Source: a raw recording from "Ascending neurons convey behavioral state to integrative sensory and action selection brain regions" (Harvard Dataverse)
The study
A screen of ascending neurons, which project from the ventral nerve cord to the brain, in adult female Drosophila. Axons were imaged in cross-section in the neck connective by two-photon microscopy while the tethered fly behaved on a ball, spontaneously or after CO2 puffs.

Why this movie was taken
One representative video was provided for each of 50 driver lines; different lines label different neurons and are not controls for each other. Top: side camera, fly facing right. Bottom: simultaneous two-photon section; cyan is OpGCaMP6f (calcium), red is tdTomato (activity-independent), whitish is both. White outlines and magenta numbers (0-3) are burned-in axon ROI marks, not fluorescence. About 0.16 µm/pixel horizontally; vertical scale unknown. 300 frames at 30 frames/s, 0-9.97 s; the two-photon image updates only about 4.3 times/s. CO2 puff from in front at 3.6-4.9 s (±0.2 s). The window was picked automatically from fluorescence traces. The video is compressed, shrunk and noisy, not dF/F; speckle can mask small changes, and black margins are probably padding or motion correction.

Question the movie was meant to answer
Does axonal calcium fluorescence change during the excerpt, and how, if at all, does it relate in time to the fly's behavior or the puff?

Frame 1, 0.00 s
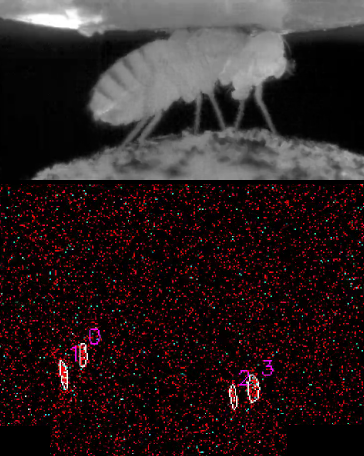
Ascending neurons keep their cell bodies and dendrites in the ventral nerve cord, where leg and body motor circuits lie, and send axons up the neck connective to the brain. They are generally thought to tell the brain what the body is doing, such as walking, resting or grooming, so that it can interpret sensations and choose actions. Here the connective is cut optically in cross-section, and driver line SS51029 labels four axon profiles, two on each side, probably left-right counterparts of the same cell types. When these axons fire, voltage-gated channels admit calcium, which binds OpGCaMP6f and raises its fluorescence within a few hundred milliseconds; clearance then lets it fall more slowly. tdTomato marks the axons regardless of activity, so it serves as a reference for movement of the tissue. A frontal CO2 puff, due at 3.6 s, will test whether the axons follow the stimulus, the behavior it evokes, or neither.

At the start the fly has its visible legs on the ball and its proboscis partly out, a rounded bulge below the head behind the forelegs; one frame cannot show whether it is standing or in mid-stride. All four axons contain tdTomato but only slightly more OpGCaMP6f than the surrounding speckle, consistent with low calcium; weak activity could be hidden.

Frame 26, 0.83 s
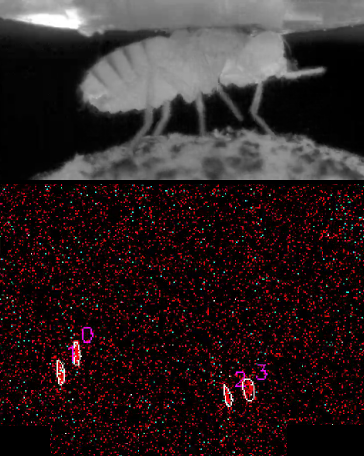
The fly walks and draws its partly extended proboscis back in. Until about 0.37 s stance legs roll the ball toward the abdomen, as expected when they push the body forward; the ball then rolls briefly headward and creeps, so propulsion lapses or reverses for a moment while the legs keep cycling. Both forelegs take part: they are off the ball together at 0.33 s, alternate afterwards, and one is out in front at 0.83 s. The mouthparts stay bulged below the head until about 0.6 s and are flush with it by about 0.8 s, so motor neurons of the gnathal ganglia retract the proboscis while leg circuits of the nerve cord go on stepping. The abdomen is also held higher by 0.83 s.

None of the four axons shows a clear OpGCaMP6f rise, though tdTomato still marks each one as the tissue shifts slightly. Neither these steps nor the retraction visibly drives these axons, which argues against a strong, simple walking signal. Weak or delayed responses could escape the slow, noisy sampling.

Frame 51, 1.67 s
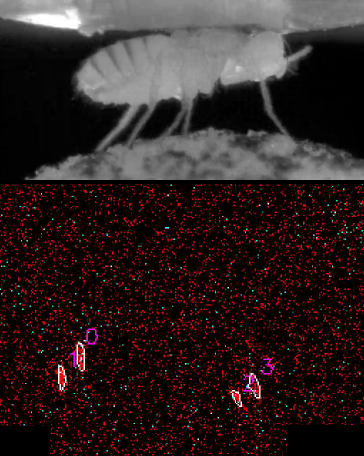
The fly settles into sustained, faster forward walking, with its mouthparts retracted. The foreleg raised at 0.83 s was in swing: it is down by 0.87-0.90 s, and one is out in front again by 0.93 s. Forelegs then swing and land repeatedly, with several cycles before one is lifted again at 1.67 s. Middle and hind legs also lift and replant, and the ball rolls toward the abdomen almost throughout, about twice as fast on average as in the first 0.8 s, as expected when stance legs push backward. Local circuits in the ventral nerve cord probably generate these cycles, with leg sensory feedback adjusting them.

The four axons keep their tdTomato, but none shows a sustained OpGCaMP6f rise; the changing outlines probably reflect tissue movement and weak-signal segmentation. Walking has now continued long enough for a slow indicator to build up, so a merely delayed response is less likely. The neurons are probably waiting on some input other than stepping, though weak activity could still be lost in the noise.

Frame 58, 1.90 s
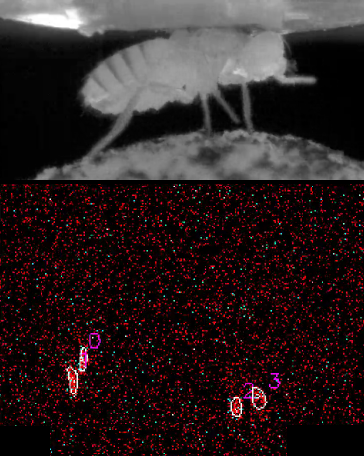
The fly briefly loses its forward drive, then pushes off again, still with no clear calcium response in the labelled axons. The ball first jerks headward between 1.67 and 1.70 s, by somewhat less than a tenth of a body length, and hardly moves from 1.70 to 1.80 s while one foreleg points ahead of the head and then comes down beside its partner; a foreleg is out in front again by 1.87 s. From 1.83 s the ball rolls toward the abdomen, carrying the planted foreleg's tip backward as a middle leg lifts. Stance-leg thrust has therefore resumed, probably through leg circuits of the ventral nerve cord that coordinate stance and swing.

The interval contains only one new two-photon image, at about 1.83 s. All four axons shift slightly and keep their tdTomato, without an OpGCaMP6f rise that stands clear of earlier image-to-image scatter. This adds little evidence about the restart, since calcium evoked by the renewed thrust would appear only in later images.

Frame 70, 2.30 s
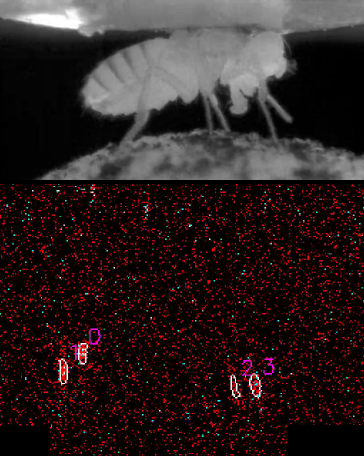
The fly begins extending its proboscis during walking and then nearly stops. At first its legs step and the ball rolls quickly toward the abdomen. By 2.03 s the mouthparts start to bulge below the head; they descend further at 2.10-2.17 s and hang behind the forelegs by 2.23-2.30 s. The ball then barely moves and the middle legs hold their stance, although one foreleg lifts again. Proboscis muscles are driven by motor neurons in the gnathal ganglia, outside the nerve cord's leg circuits. Extension precedes the CO2 puff, so it appears spontaneous; whether it causes the slowing is unclear.

In new two-photon images, at about 2.10 and 2.30 s, the axons shift and change spacing, and faint signal enters the far edge of the section. The extending proboscis probably tugs on neck tissue. No axon shows a clear OpGCaMP6f rise over its tdTomato, but extension is too recent to exclude a delayed or accumulating response.

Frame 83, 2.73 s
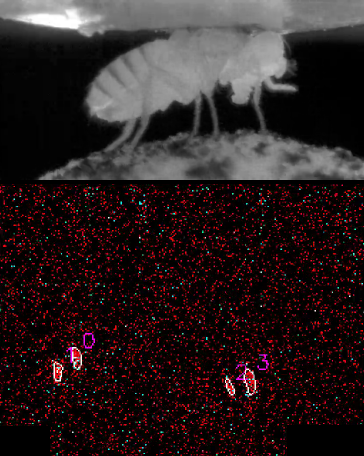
The fly resumes walking while its proboscis is still out, then starts to draw the mouthparts back in, so the near-stop at 2.30 s was only brief. From 2.37 to 2.53 s the middle legs sweep backward in stance, then swing forward by 2.60 s. The ball rolls toward the abdomen through 2.73 s, and a foreleg is again out in front of the head. The proboscis hangs far down until about 2.53 s, then shortens to a stub by 2.73 s. Brain motor neurons for the mouthparts and leg circuits of the nerve cord therefore run side by side here, which weakens the idea that extension halts walking.

The only new two-photon image, at about 2.53 s, shows all four axons shifted sideways together, probably tissue movement. Their tdTomato looks denser, but OpGCaMP6f does not visibly rise. It samples calcium about half a second after extension began, which argues against a strong, fast proboscis response; a response to retraction cannot yet be judged.

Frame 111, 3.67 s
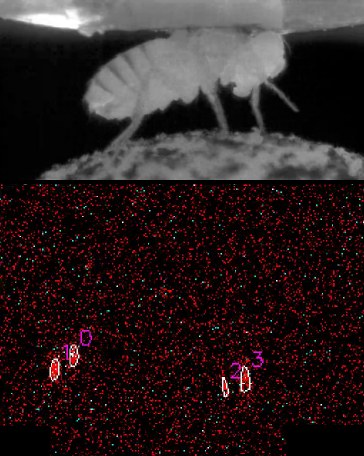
The fly keeps its proboscis partly out while its walking gradually eases, and the four axons stay quiet up to the expected puff onset. The mouthparts have shortened to a stub but do not go fully back: a rounded bulge persists below the head, with small changes in size, through 3.67 s. The ball rolls toward the abdomen until about 3.27 s, then makes little progress from 3.3 to 3.6 s, although the legs keep moving: a foreleg is raised ahead of the head at 3.20 s while a hind leg trails behind the abdomen, and a foreleg lifts again at 3.67 s. Incomplete retraction alongside stepping again suggests that brain motor neurons for the mouthparts and the nerve cord's leg circuits can run independently.

Four new two-photon images show the axons shifting together with their tdTomato, without an OpGCaMP6f rise above the speckle. They reach about 1.5 s past the start of extension, so neither full extension nor partial retraction drove a clear response. In other work, some ascending neurons build up activity over repeated extensions, so this does not rule out slow integration. The CO2 may just have begun, too recently to judge.

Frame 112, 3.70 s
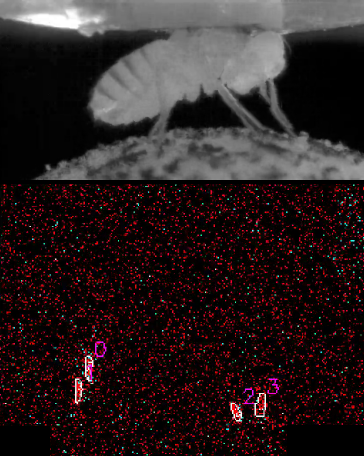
The fly abruptly reverses within a single video frame, close to the expected onset of the frontal CO2. The visible planted tips of a hind leg, a middle leg and a foreleg all shift toward the head together, the abdomen drops and moves forward slightly, and the ball's own markings jump headward by about a fifth of a body length, by far the largest backward roll so far. Stance legs have therefore pushed the body backward together rather than alternating as in forward walking. The mouthparts, partly out until now, also flatten toward the head. CO2 is avoided by flies through Gr63a/Gr21a sensory neurons in other work [PMC8076854], and descending commands to the leg circuits probably trigger such a retreat, though a puff may also act as a mechanical stimulus. Puff timing is uncertain by 0.2 s, and one frame cannot separate sustained backing from a startle jerk.

The new two-photon image shows all four axons displaced several micrometers with altered spacing, so the lurch probably strained the neck tissue. OpGCaMP6f specks around axons 0 and 1 are denser than background, but no denser than in the busiest earlier image. It is too early to expect a calcium response.

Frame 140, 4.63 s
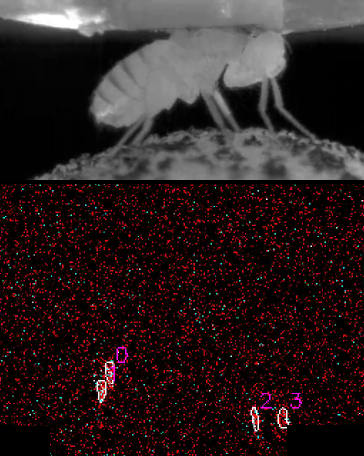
The fly follows the lurch with a slower retreat, repositions its legs, then freezes in a braced stance while the CO2 is probably still on. Hind legs reach straight back behind the abdomen at 3.80 and 3.87 s, as backward steps require, and the ball rolls headward again from 3.83 to 4.00 s. It drifts a similar distance back toward the abdomen by about 4.4 s, and from 4.47 s legs and ball are almost motionless, with the forelegs planted well forward. This favors a short retreat over a single startle jerk. The mouthparts are now fully tucked in, and the gap between head and thorax widens from about 3.77 s, so the neck is held in a new posture. Descending input from CO2-sensing pathways is probably reshaping leg-circuit output.

Four new two-photon images show the axons displaced further at 3.93 s, with axons 0 and 1 drawn together and 2 and 3 spread from about 3 to 5 µm apart, as a changed neck posture would produce. Around axons 0 and 1, OpGCaMP6f specks at 3.93 and 4.63 s are the densest so far without added tdTomato, but at 4.17 and 4.40 s they are back at the earlier level, and axons 2 and 3 do not follow. A strong, fast response to CO2 or retreat is therefore unlikely; a weak one in axons 0 and 1 is possible.

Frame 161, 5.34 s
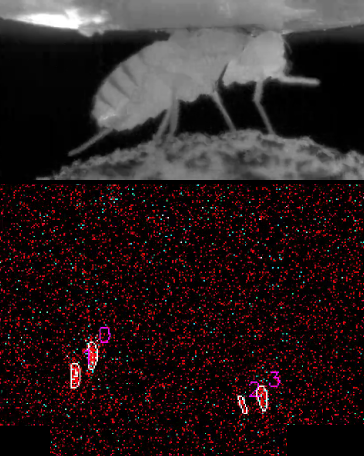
The fly holds its braced stance until about 5.03 s, then starts moving its legs again close to the expected end of the puff. A first small shift rolls the ball slightly headward, a foreleg points straight out ahead of the head by 5.20 s, and from about 5.23 s the ball rolls quickly toward the abdomen; a hind leg trails behind the abdomen at 5.34 s. Vigorous forward walking has therefore replaced the pause, and the gap behind the head narrows as it does so. Loss of CO2-sensing input may release the leg circuits, but the 0.2 s uncertainty in puff timing and the fly's spontaneous pauses leave a coincidence possible.

The axons stay nearly in place during the pause and shift markedly as movement resumes, with axons 2 and 3 returning to their usual spacing by 5.34 s, which supports the idea that posture and effort strain the neck tissue. OpGCaMP6f specks around axons 0 and 1 are dense once more at 5.10 s and fewer by 5.34 s. Taken over the retreat and pause they are about a third more numerous than before the puff, a marginal difference confined to that pair, so a weak response there remains possible but unproven. A response to the restart is too early to judge.

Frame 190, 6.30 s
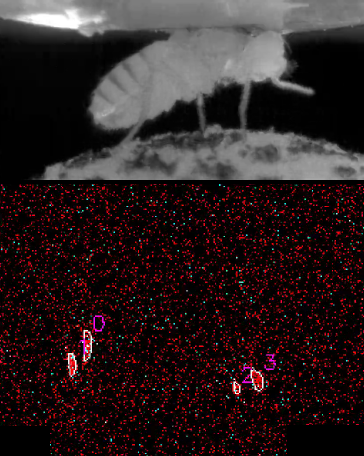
The fly keeps walking after the puff, in bursts, and the four axons remain without a clear calcium response. Fast forward strides last until about 5.5 s; from about 5.6 to 5.8 s the ball makes no net progress although legs still lift and land; forward thrust then returns, slows near 6.0 s and builds again by 6.3 s. A hind leg reaches back past the abdomen at 5.97 s, and from 5.97 to 6.14 s the planted foreleg tip and a nearby ball marking shift together toward the abdomen. Each time a foreleg is extended ahead of the head it soon lands beside its partner, so these are repeated swings rather than a search for lost footing. Leg circuits evidently keep cycling while the thrust they deliver rises and falls.

Axons 0 and 1 crowd together around 5.8-6.0 s and separate again just afterwards, probably as movement strains the neck tissue. OpGCaMP6f specks around them are only slightly more frequent than before the puff and do not build up. With walking resumed for about 1.3 s, a strong response to the restart or the puff's end is unlikely.

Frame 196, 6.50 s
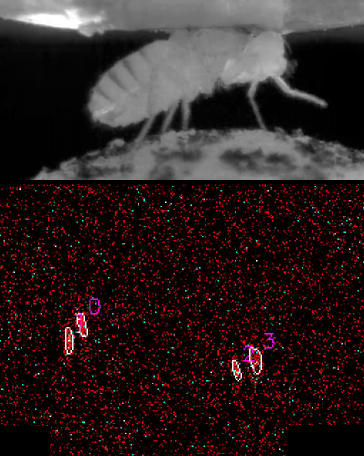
The fly strides forward rapidly, its forelegs swinging and landing in quick succession. A foreleg held ahead of the head tilts down by 6.34 s, and by 6.37 s one is planted while another is raised beside the antennae. Both are on the ball at 6.44 s, then one is out in front again. Swings this brief, probably about 0.15 s per cycle, make the repeated-swing reading of the 6.30 s note likelier than a reach for lost footing. Stance legs drive the ball toward the abdomen, fast at first and then more slowly; its markings also drift upward, so the fly may be adding a turn or sidestep.

The only new two-photon image, at 6.50 s, shows all four axons displaced together, with axons 0 and 1 closer, probably as effort strains the neck. None gains OpGCaMP6f relative to tdTomato. Because walking was already well established, this further weakens a strong stepping response, although calcium evoked by these latest strides would appear later.

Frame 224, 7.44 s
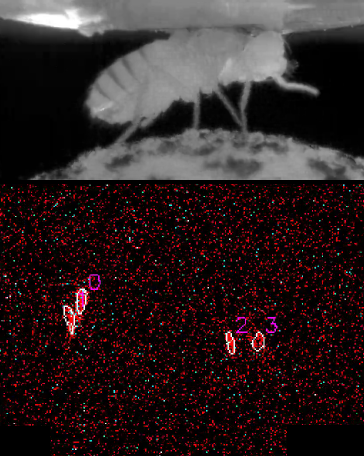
The fly walks forward in surges separated by a lull, while the labelled axons still show no clear calcium response to the fast strides at about 6.5 s. A foreleg rises to antennal height at 6.67 s, and both forelegs come down together by 6.80 s. From about 6.83 to 7.0 s stance legs roll the ball quickly toward the abdomen, at roughly three to four body lengths per second; it then nearly stalls and creeps until about 7.27 s, and speeds up again from about 7.33 s as a middle leg swings forward at 7.44 s. Leg circuits are probably raising and lowering their drive several times a second while the stepping rhythm continues.

By 7.44 s axons 0 and 1 nearly touch, whereas 2 and 3 have spread and come level. Such uneven displacement suggests the neck tissue is deforming, not just sliding. All four axons have also moved upward in the section since about 6.3 s. tdTomato remains in all four, without a matching OpGCaMP6f rise across four new images. Nearly a second after those rapid strides, a merely delayed response to them is less likely.

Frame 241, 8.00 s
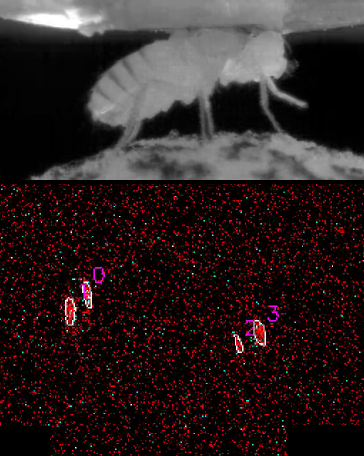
The fly finishes a fast forward surge and then slows, still stepping. Stance legs roll the ball quickly toward the abdomen until about 7.67 s; from about 7.7 to 8.0 s it makes little net progress, with one brief headward roll near 7.87 s. The forelegs keep swinging: one is held level ahead of the head at 7.74 s, angled steeply down at 7.80 s and up again by 7.90 s. The two middle legs are spread fore and aft at 7.90 s and pass beside each other at 8.00 s, as expected if left and right legs step in alternation. Coupled leg circuits in the nerve cord probably keep this alternation going even as thrust falls.

Two new two-photon images show axons 0 and 1 separating again while 2 and 3 draw closer and become uneven in height, which fits reversible deformation of the neck tissue. tdTomato fills axon 3 more densely and axon 2 looks narrower, probably as each moves relative to the focal plane. OpGCaMP6f specks near axon 0 are no denser than before the puff, so continued stepping still evokes no visible calcium response.

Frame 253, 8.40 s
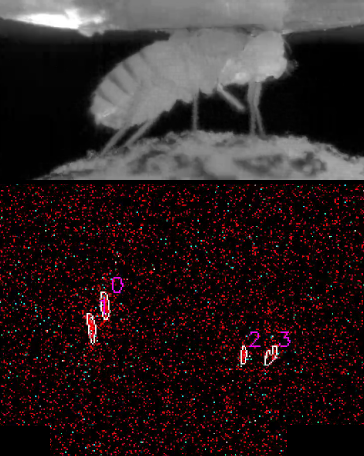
The fly walks forward at a modest pace and speeds up at the end, without visibly activating any of the four outlined axons. The ball rolls toward the abdomen unevenly until about 8.3 s, then faster through 8.40 s. A middle leg swings forward at 8.07 s and is planted by 8.14 s. One foreleg points out ahead of the head at 8.27 s, and both are on the ball by 8.40 s as a middle leg swings again. Leg circuits probably continue the alternating rhythm, though the fastest steps are barely resolved.

Two new two-photon images show axons 0 and 1 touching, then separating, while tdTomato in axon 3 weakens, probably because the axon tilts or moves out of the focal plane. OpGCaMP6f stays low in all four. A compact spot of mixed OpGCaMP6f and tdTomato appears between the two axon pairs, away from every outline, but only in the first of these images. Its tdTomato suggests a labelled process or tissue fragment briefly entering the plane rather than an axonal calcium response.

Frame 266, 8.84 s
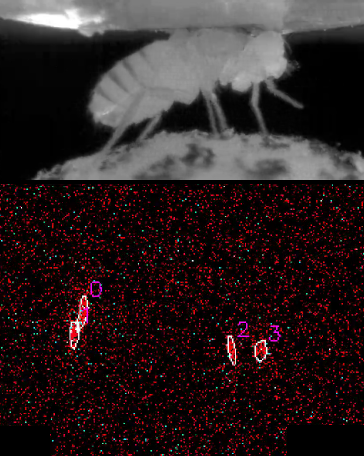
The fly brings its walk nearly to a stop and starts to push its mouthparts out, still with no clear calcium response in the four axons. Stance thrust first rolls the ball quickly toward the abdomen, but its markings barely move from 8.54 to 8.60 s, advance again by 8.70 s, and are almost still from 8.77 to 8.84 s. A small bulge shows below the head during the first lull, shrinks as the ball advances, and is clear by about 8.77 s as the walk stalls, so mouthpart drive and loss of propulsion rise together here. Stepping continues: one foreleg is out level with the lower head at 8.47 s, both are on the ball at 8.60 s and again at 8.73 s, and one is raised by 8.77 s. A middle leg still swings forward by 8.84 s, so leg circuits are probably lowering propulsion without yet stopping the rhythm.

In the two new two-photon images, axons 0 and 1 crowd together, again suggesting deformation of the neck tissue. tdTomato refills axon 3, supporting its earlier dimming as a focal-plane effect, while OpGCaMP6f does not rise with it. Calcium evoked by the slowing or the mouthparts could appear only later.

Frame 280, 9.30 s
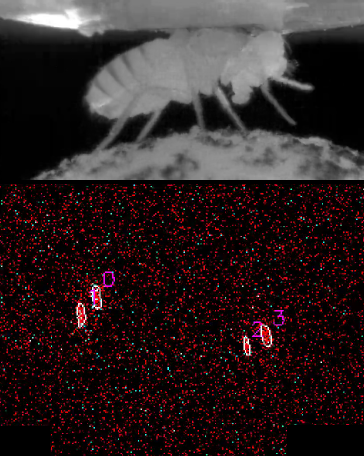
The fly stays nearly stopped while its proboscis, already bulging at the start, extends further, and then begins to push off again. Ball markings barely move from 8.84 to 9.14 s while a middle leg and the forelegs still reposition, so the lull is a loss of propulsion rather than of all leg movement. The mouthparts descend noticeably from about 9.03 s and hang lowest by 9.24-9.30 s, though less far than at 2.5 s. Extension thus grows during a lull that overlapped its start. Neither can be said to cause the other from this timing; a shared change in brain state might promote both. Between 9.24 and 9.30 s the ball rolls toward the abdomen and both forelegs appear lifted, so walking restarts with the proboscis still out.

New two-photon images at about 9.07 and 9.30 s show axons 0 and 1 touching, then separating, while 2 and 3, spread during the lull, draw together as thrust returns, as if neck shape followed walking effort. No OpGCaMP6f rise accompanies tdTomato, about half a second into the slowing and the early extension; a response to the fuller extension is still too early to judge.

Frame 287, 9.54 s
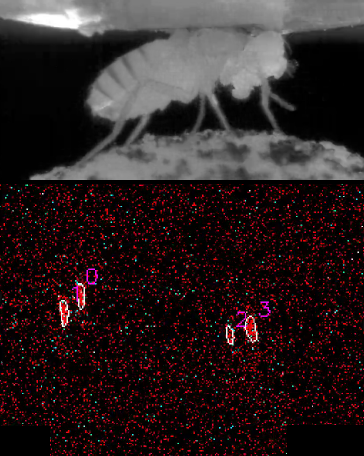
The fly pushes off in a brief burst and then loses propulsion again, with its proboscis still partly out. Both forelegs stay lifted through 9.34 s and are on the ball by 9.40 s. By 9.47 s one is planted farther back while the other reaches ahead. Stance thrust rolls the ball quickly toward the abdomen until about 9.47 s, but its markings then barely move through 9.54 s. During that lull the forelegs apparently trade roles, one landing forward as the other lifts, while the middle legs hold their stance. Leg circuits can evidently swing a limb with little net thrust, as at 8.84-9.14 s.

In the only new two-photon image, at 9.54 s, all four axons shift sideways together with their tdTomato, probably as the push-off moves the neck tissue; axons 2 and 3 also shift vertically more than 0 and 1. OpGCaMP6f does not rise. Nearly 0.8 s after the mouthparts clearly emerged and half a second after they extended further, this weakens a strong, fast response to the second extension; one to the latest push-off may still be developing.

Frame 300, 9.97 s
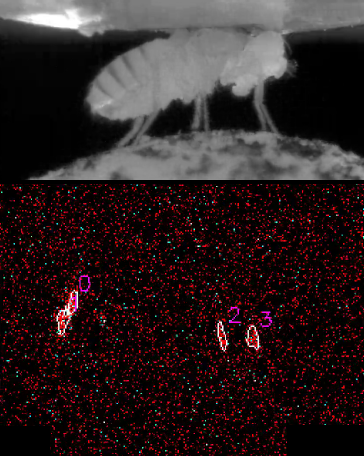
The fly gathers its legs under the body with little sustained forward thrust, and no labelled axon shows a clear calcium rise as the excerpt ends. The ball even creeps slightly headward around 9.6-9.7 s before settling. The raised foreleg is planted by 9.60 s, the outstretched hind leg comes in, and the spread middle legs draw together by 9.84 s. From 9.90 to 9.97 s the trailing foreleg joins its partner and the middle legs shift backward while the hind legs stay put, suggesting postural adjustment by local leg circuits. The proboscis remains partly out.

The new two-photon image, by 9.84 s, shows axons 0 and 1 touching and 2 and 3 farther apart, probably from neck strain. OpGCaMP6f does not clearly rise about a second after the mouthparts emerged; mixed specks beside axons 0 and 1 lie outside the outlines. Across this excerpt, walking, pauses and proboscis movements are not followed by a clear response. The puff, retreat and pause coincide with at most a weak, uncertain increase around axons 0 and 1. Other small signals could be hidden, and an untested behavior may drive these neurons.

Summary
Ascending neurons collect information from the nerve cord's motor circuits and send it through the neck to the brain. Spiking raises axonal calcium, reported by OpGCaMP6f; tdTomato reports only the axon's presence. Over this excerpt the fly changed its behavior several times while four SS51029 axons showed no clear calcium rise. Its proboscis was partly out at the start and retracted by about 0.8 s. It walked forward with brief lulls near 0.4-0.8, 1.7 and 2.3 s, and extended its proboscis fully from about 2.0 to 2.7 s, keeping it partly out until the puff. At 3.70 s, near expected CO2 onset, the ball rolled headward by about a fifth of a body length in one video frame as the fly lurched backward. A slower retreat to about 4.0 s and leg repositioning followed, then a braced stance from about 4.5 to 5.0 s. Forward walking resumed at about 5.2 s, near the expected puff end, and came in surges, for example at 5.3-5.5, 6.8-7.0, 7.3-7.7 and 8.3-8.5 s, before nearly stopping by 8.77 s. A second extension emerged as the walk stalled, grew from about 9.0 s and remained partial to the end, with one brief push-off. The axons shifted and changed spacing, probably because posture and movement strained the neck.

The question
The movie answers this partly. No axon shows a sustained, obvious OpGCaMP6f rise, although obvious rises can be measured in the same kind of video from other driver lines. During walking, lulls and both extensions, OpGCaMP6f stays at its starting level, slightly above background, while tdTomato persists. This argues against strong, prompt responses to walking or extension. From 3.70 to 5.10 s, spanning lurch, retreat and pause, OpGCaMP6f specks around axons 0 and 1 are about a third more numerous than before the puff, without added tdTomato; axons 2 and 3 do not follow. The difference is marginal and uneven between images, and single earlier images come close to it, so it is a possible weak response, not an established one, and it could not be assigned to CO2, retreat, pause or neck posture separately. Speckle, movement, one trial and the absence of dF/F leave other small changes possible.

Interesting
1. Axons 2 and 3 lie about 3 µm apart during most walking but spread to 4-5 µm in the retreat and braced stance and in several later images when forward drive was weak, while 0 and 1 tend to draw together. All four also move upward in the section between about 6.3 and 7.4 s and stay there. Neck shape may follow posture and effort, with slow settling or drift added. I am confident of the displacement, not its cause. Volumetric tdTomato imaging with tracked head posture would test this.

2. Proboscis extension twice begins close to a loss of forward drive, yet the proboscis is also out during fast walking at the start and around 2.4 s. A shared brain state may promote extension and lulls without one causing the other. Confidence is low; tracking many bouts and activating proboscis motor neurons would test it.

3. The retreat gives way to bracing, with the proboscis tucked in, then to fast forward walking near puff end. CO2 might first trigger escape, then suppress walking and extension. Confidence is low to moderate from one trial; vary puff duration, use air controls and silence CO2 receptor neurons.

